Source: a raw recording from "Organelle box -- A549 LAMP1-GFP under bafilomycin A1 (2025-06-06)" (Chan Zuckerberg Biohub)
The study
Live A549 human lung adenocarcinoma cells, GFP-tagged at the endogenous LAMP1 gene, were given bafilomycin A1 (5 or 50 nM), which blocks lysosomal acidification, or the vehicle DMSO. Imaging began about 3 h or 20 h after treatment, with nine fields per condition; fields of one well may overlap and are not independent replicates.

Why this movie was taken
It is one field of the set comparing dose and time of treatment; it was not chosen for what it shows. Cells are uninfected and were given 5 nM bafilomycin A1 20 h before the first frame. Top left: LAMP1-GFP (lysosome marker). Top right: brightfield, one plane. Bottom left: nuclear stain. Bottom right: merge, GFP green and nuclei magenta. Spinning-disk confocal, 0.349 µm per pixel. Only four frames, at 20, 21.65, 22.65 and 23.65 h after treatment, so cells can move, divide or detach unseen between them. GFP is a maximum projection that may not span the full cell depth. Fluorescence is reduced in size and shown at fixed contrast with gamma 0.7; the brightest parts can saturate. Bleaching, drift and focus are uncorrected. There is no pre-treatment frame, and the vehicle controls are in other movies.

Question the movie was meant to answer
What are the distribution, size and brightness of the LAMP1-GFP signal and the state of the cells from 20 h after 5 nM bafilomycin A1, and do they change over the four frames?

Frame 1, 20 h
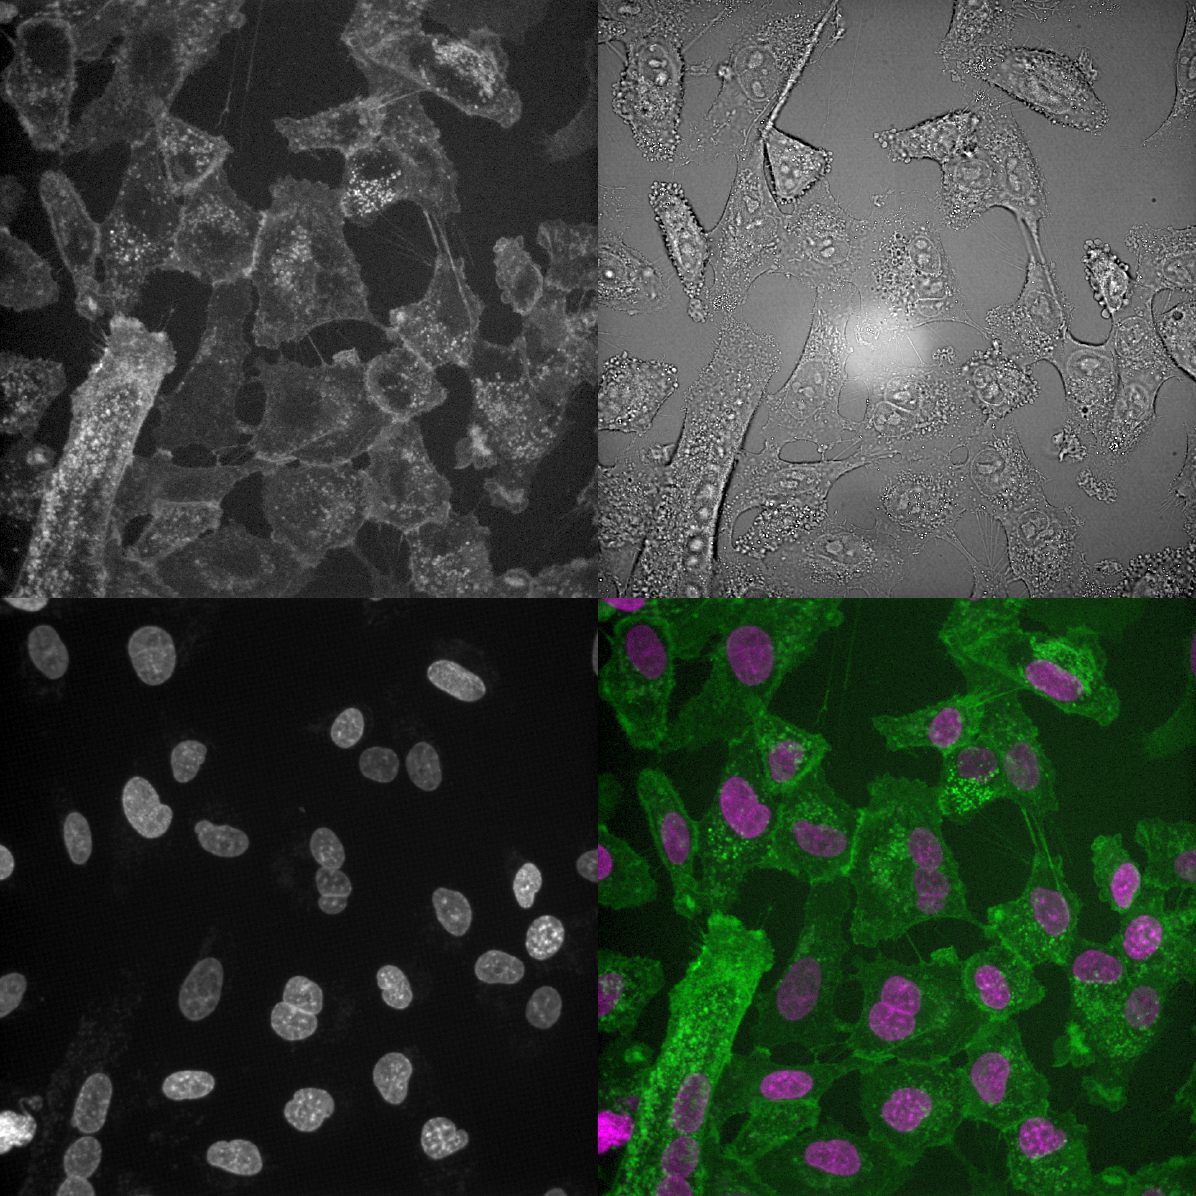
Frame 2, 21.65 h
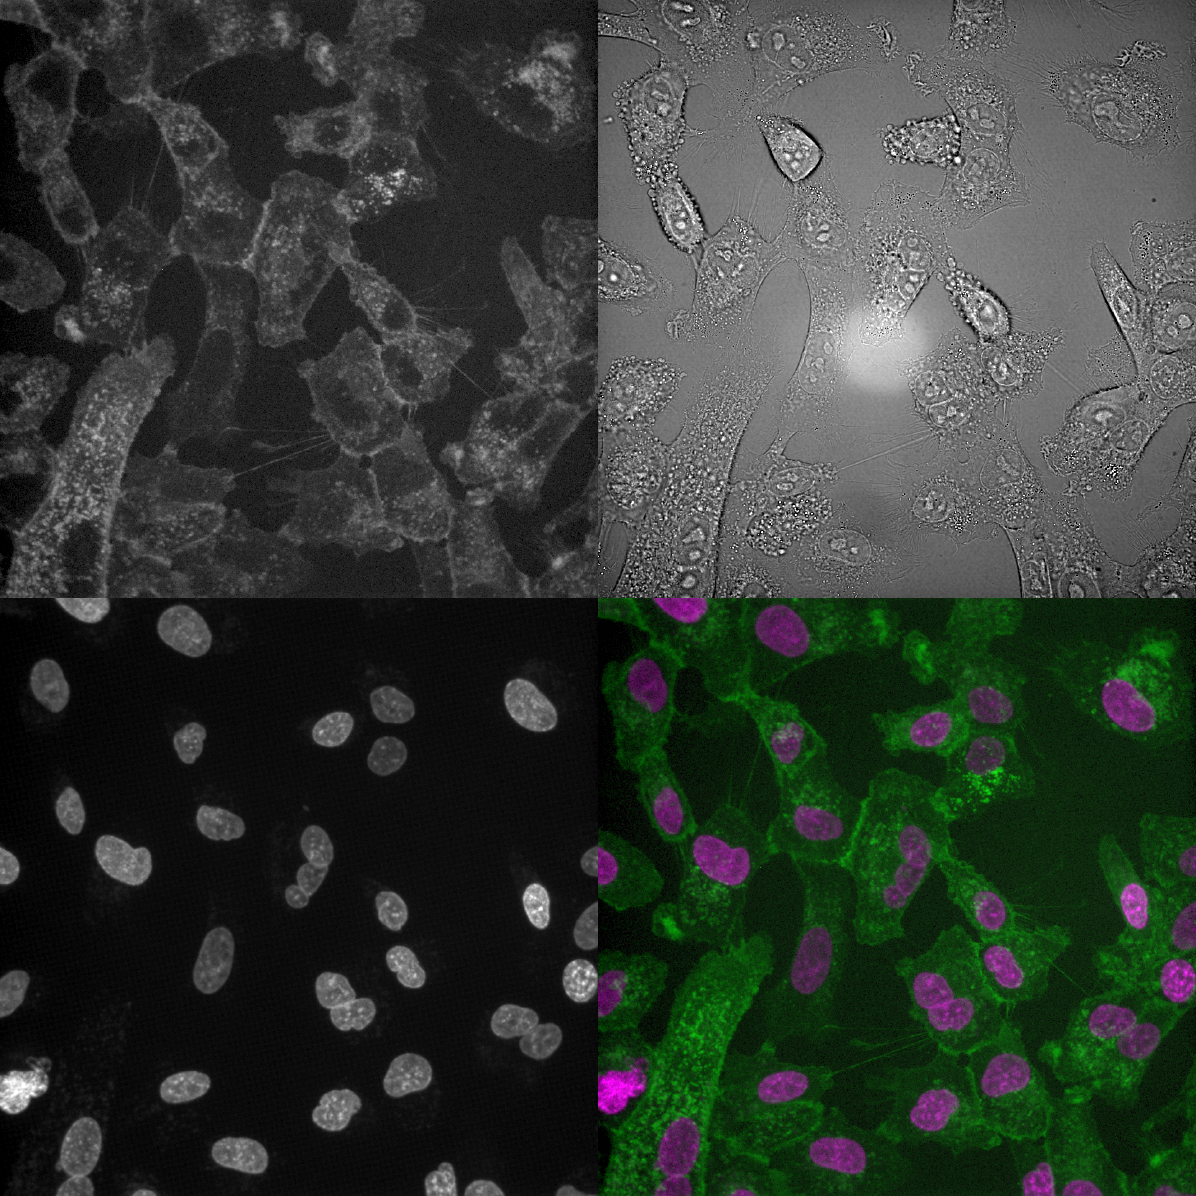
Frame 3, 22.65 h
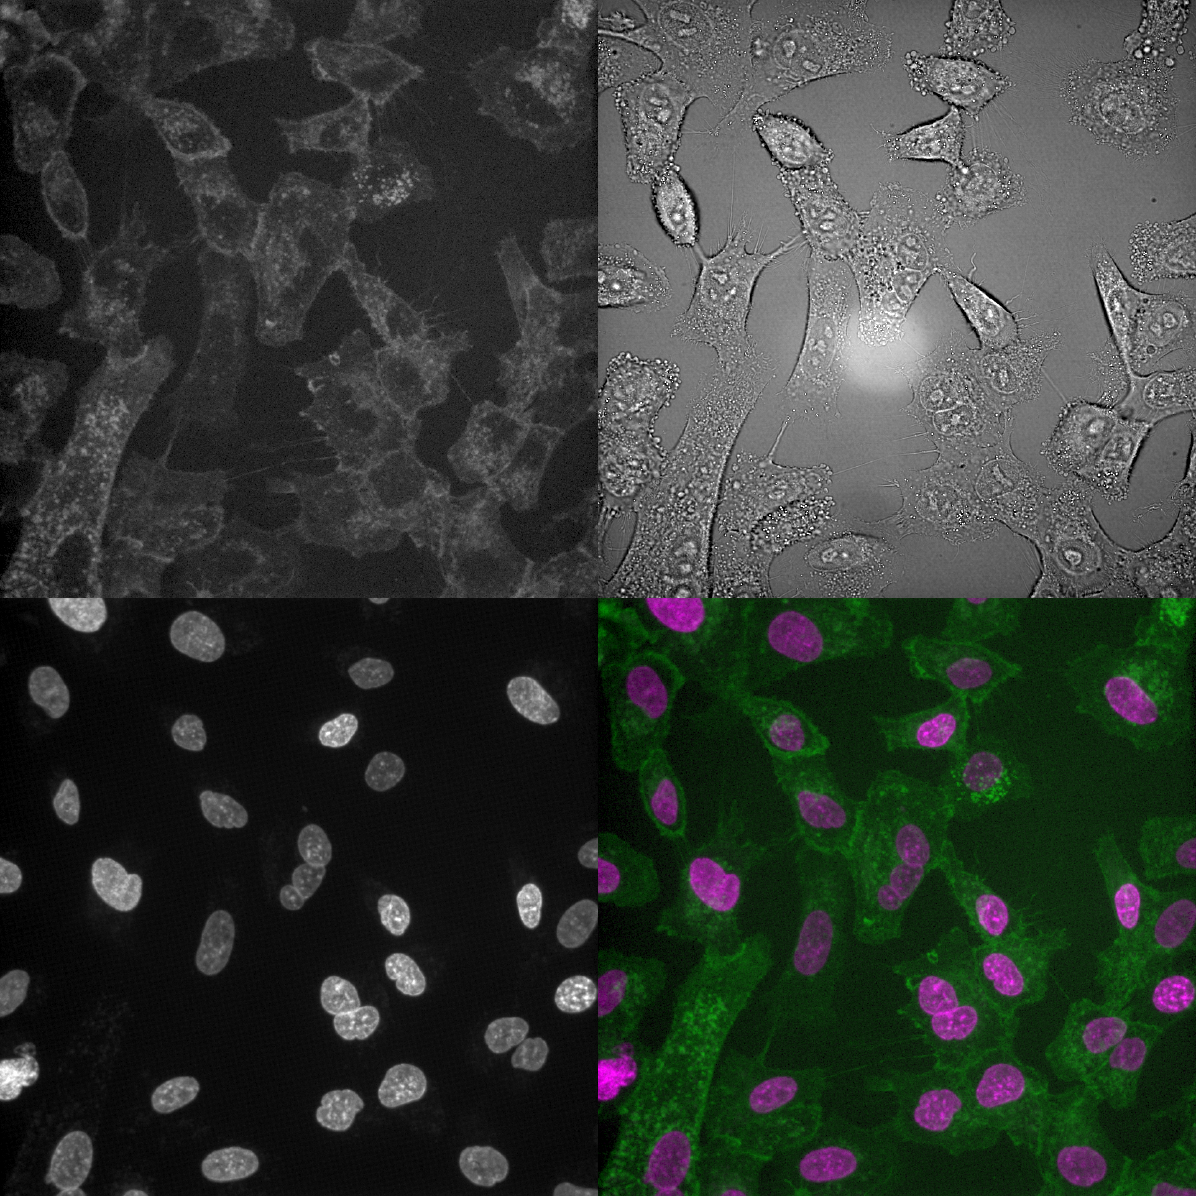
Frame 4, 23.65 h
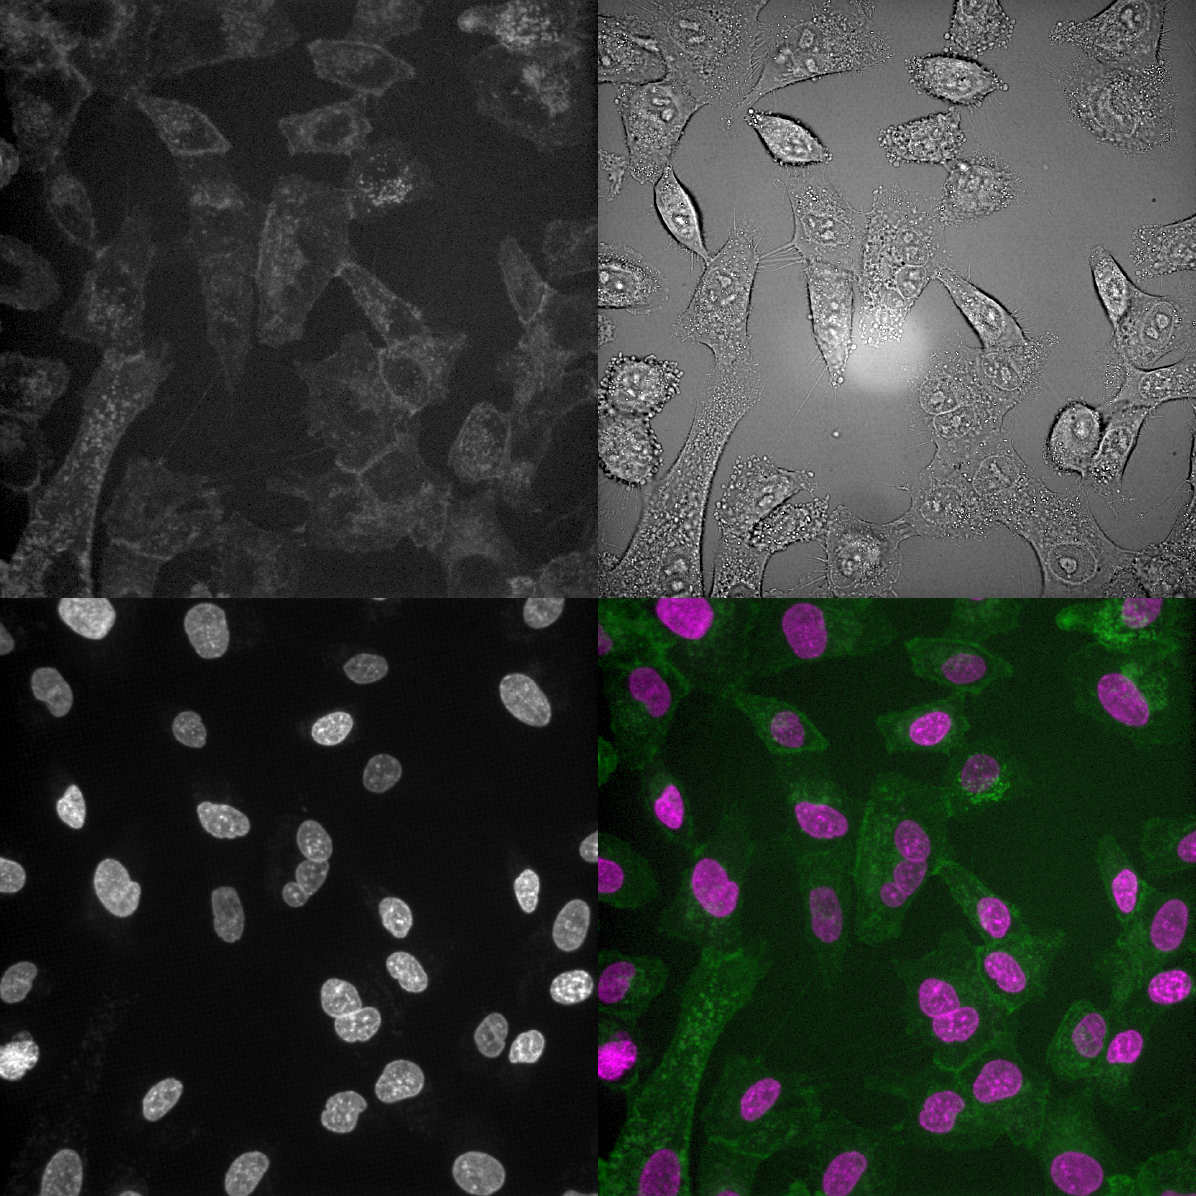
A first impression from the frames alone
Nuclear stain rises in abrupt, asynchronous steps, cell by cell. Seen: single nuclei brighten strongly between consecutive frames (earlier measurement 1.7- to 2.3-fold in an hour) while neighbours change little. The triangular cell's nucleus stays bright after the cell re-spreads, and at least one brightening cell is spread rather than contracted, so squeezing alone does not explain it. Known: nuclear signal from permeant DNA dyes depends on uptake, efflux and chromatin accessibility. Inference: each cell may cross a threshold, such as loss of dye efflux through an ATP-dependent pump, a change in membrane permeability, or a chromatin change under imaging stress. Vehicle nuclei also brighten, so bafilomycin need not be the cause.

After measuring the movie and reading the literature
Nuclear dye jumps one cell at a time
During repeated imaging the DNA dye in single nuclei rises about 1.4- to 3-fold between two frames, at different times in neighbouring cells; vehicle-treated cells show it more than the drug-treated ones, so the drug is not needed, and a change in how each cell takes up or keeps the dye is likely but untested.

What could not be tested comes first. There is no z-stack, pump inhibitor, impermeant dye, histone reporter or unlit control, and the dye is unnamed. Mechanism and trigger are therefore inferred.

The observation holds. All 3 named nuclei brighten mainly in one interval: 228, 230, 392, 395; 184, 205, 228, 449; 161, 179, 187, 317. In the main movie 6 of 21 tracked nuclei rise more than 1.35-fold and 15 do not. Half-maximum nuclear area is unchanged (x1.04, n=7) while integrated signal rises 1.84-fold, so squeezing does not explain it. An apparent swelling in an earlier measurement was partly due to a fixed threshold.

It repeats in 4 of 5 other movies; the fifth is out of focus. Vehicle cells show it more: 5 of 5 tracks in DMSO 20 h and 14 of 15 in DMSO 3 h. Bafilomycin is not the cause.

In the main movie, nuclei sharing a cell rise alike in 2 of 2 measurable multinucleate cells, while close nuclei of separate cells differ in 2 of 2. This hints that the event belongs to the cell, favouring uptake or efflux. It is a small sample, and sibling nuclei would also share a chromatin response.

Several measurements limit the claim. Ratios are graded, most nuclei drift upward, and some climb over two intervals, so a threshold or abrupt switch is not shown at 1-1.65 h sampling. Starting brightness predicts the rise in only 6 of 15 intervals. Large-scale shrinkage follows in DMSO 20 h (12 of 18 bright nuclei) but not in DMSO 3 h (0 of 15) or the main movie (0 of 9). Stress from dye and light is plausible, as GFP loses about half its signal everywhere, but slow lagged loading is a serious rival.

Raw-data handling: whether the nuclear panel is a projection or one plane is not stated. A focus shift could alter one nucleus, but similar gains in two siblings, sustained levels and flat nearby nuclei make it unlikely, not impossible. Gamma was inverted assuming a zero black point; small ratios may be off.

One reverse pattern deserves a check: 9 of 25 and 9 of 25 nuclei are bright at frame 3 after 20 h in 5 nM bafilomycin, against 55 of 60 in the three other wells. It is one well, uncontrolled.

The nearest paper opened, PMC5113006, shows variable dye efflux among A549 cells; what remains is the timed, asynchronous rise in individual cells. Practical lesson: in these movies stain brightness cannot be read as DNA content.

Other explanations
1. Slow passive dye loading with a lag that differs by cell, no stress needed (about 20 %). For: graded ratios, upward drift of most nuclei, near-plateau in the 3 h movies. Against: flat then sharp traces such as 228, 230, 392, 395. Test needed: stain time and dose, unlit arm; not available.
2. Chromatin or dye-site accessibility (about 12 %). For: CV rises with brightness, 0.33 to 0.53 in the spindle cell. Against: size of gain; local laser damage lowers Hoechst intensity in PMC12913851. Shared behaviour of sibling nuclei does not exclude it, as they share cytoplasm and cell-cycle state.
3. Focus, thickness or contraction (about 6 %). For: no z-stack, projection type unknown. Against: half-maximum area x1.00-1.04 in all five movies, a stepper that stays spread, flat nearby nuclei.
4. Gain or display (below 2 %): other nuclei in the same frame stay near x1.0-1.1.
5. Bafilomycin as cause (below 3 %): vehicle shows more.
6. Extra light from overlapping fields: rise greater to the right in one interval of the second 5 nM field (rho 0.82, p<0.001); no positive x-gradient elsewhere: DMSO 20 h frame 2->3 was opposite (rho -0.53, p 0.04), and 5 nM 3 h had a y-gradient in frame 2->3 (rho -0.58, p 0.01). Many tests, no consistent pattern.

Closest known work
Nearest: PMC5113006 (opened, passages). Same: A549 cells retain Hoechst to different degrees through ABCG2 efflux. Differs: flow cytometry and modelling, no rise followed in one cell in time.
PMC6123973 (opened, passages): live Hoechst intensity followed every 20 min in H322 cells; after saturation only marginal fluctuation, attributed to efflux. Differs: no asynchronous 2-fold rise.
PMC11468280 (opened, passages): toxicity of low Hoechst doses, phototoxicity discussed; no such rise in the passages read.
PMC3599614 (opened, passages): neurons imaged 6 h with Hoechst without toxicity, which speaks against stress being inevitable.
PMC12913851 (opened, passages): local laser damage lowers Hoechst intensity.
PMC8718804, PMC11567556 (abstracts), PMC3196862 (abstract): phototoxicity; side population depends on viability and staining. Greater Hoechst uptake in early apoptosis is recalled from memory, not found.
Left as new: time-resolved, asynchronous rise in single A549 cells, alike in sibling nuclei (2 of 2 cells). The dye here is unnamed, so the link to Hoechst is an inference.

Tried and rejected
Contraction (half-maximum area constant). Nuclear swelling (the x1.14 in a check disappears with a half-maximum outline). Gain or display drift. Bafilomycin as cause. Field-position light dose as general cause. Spread between neighbours: pairs 50-100 px apart only slightly more alike than distant ones. Clean two-state step (graded ratios, two-interval climbs). Brightening predicts death: only in DMSO 20 h on a large scale; in the second 5 nM field bright nuclei sit in more contrasted cells (p 0.0005), not in main (p 0.12) or DMSO 3 h (p 0.94). More sibling pairs in the other movies: the 11 close pairs listed there gave no clear usable sibling pair that rose. Tracks across the 1.65 h gap are the least secure.

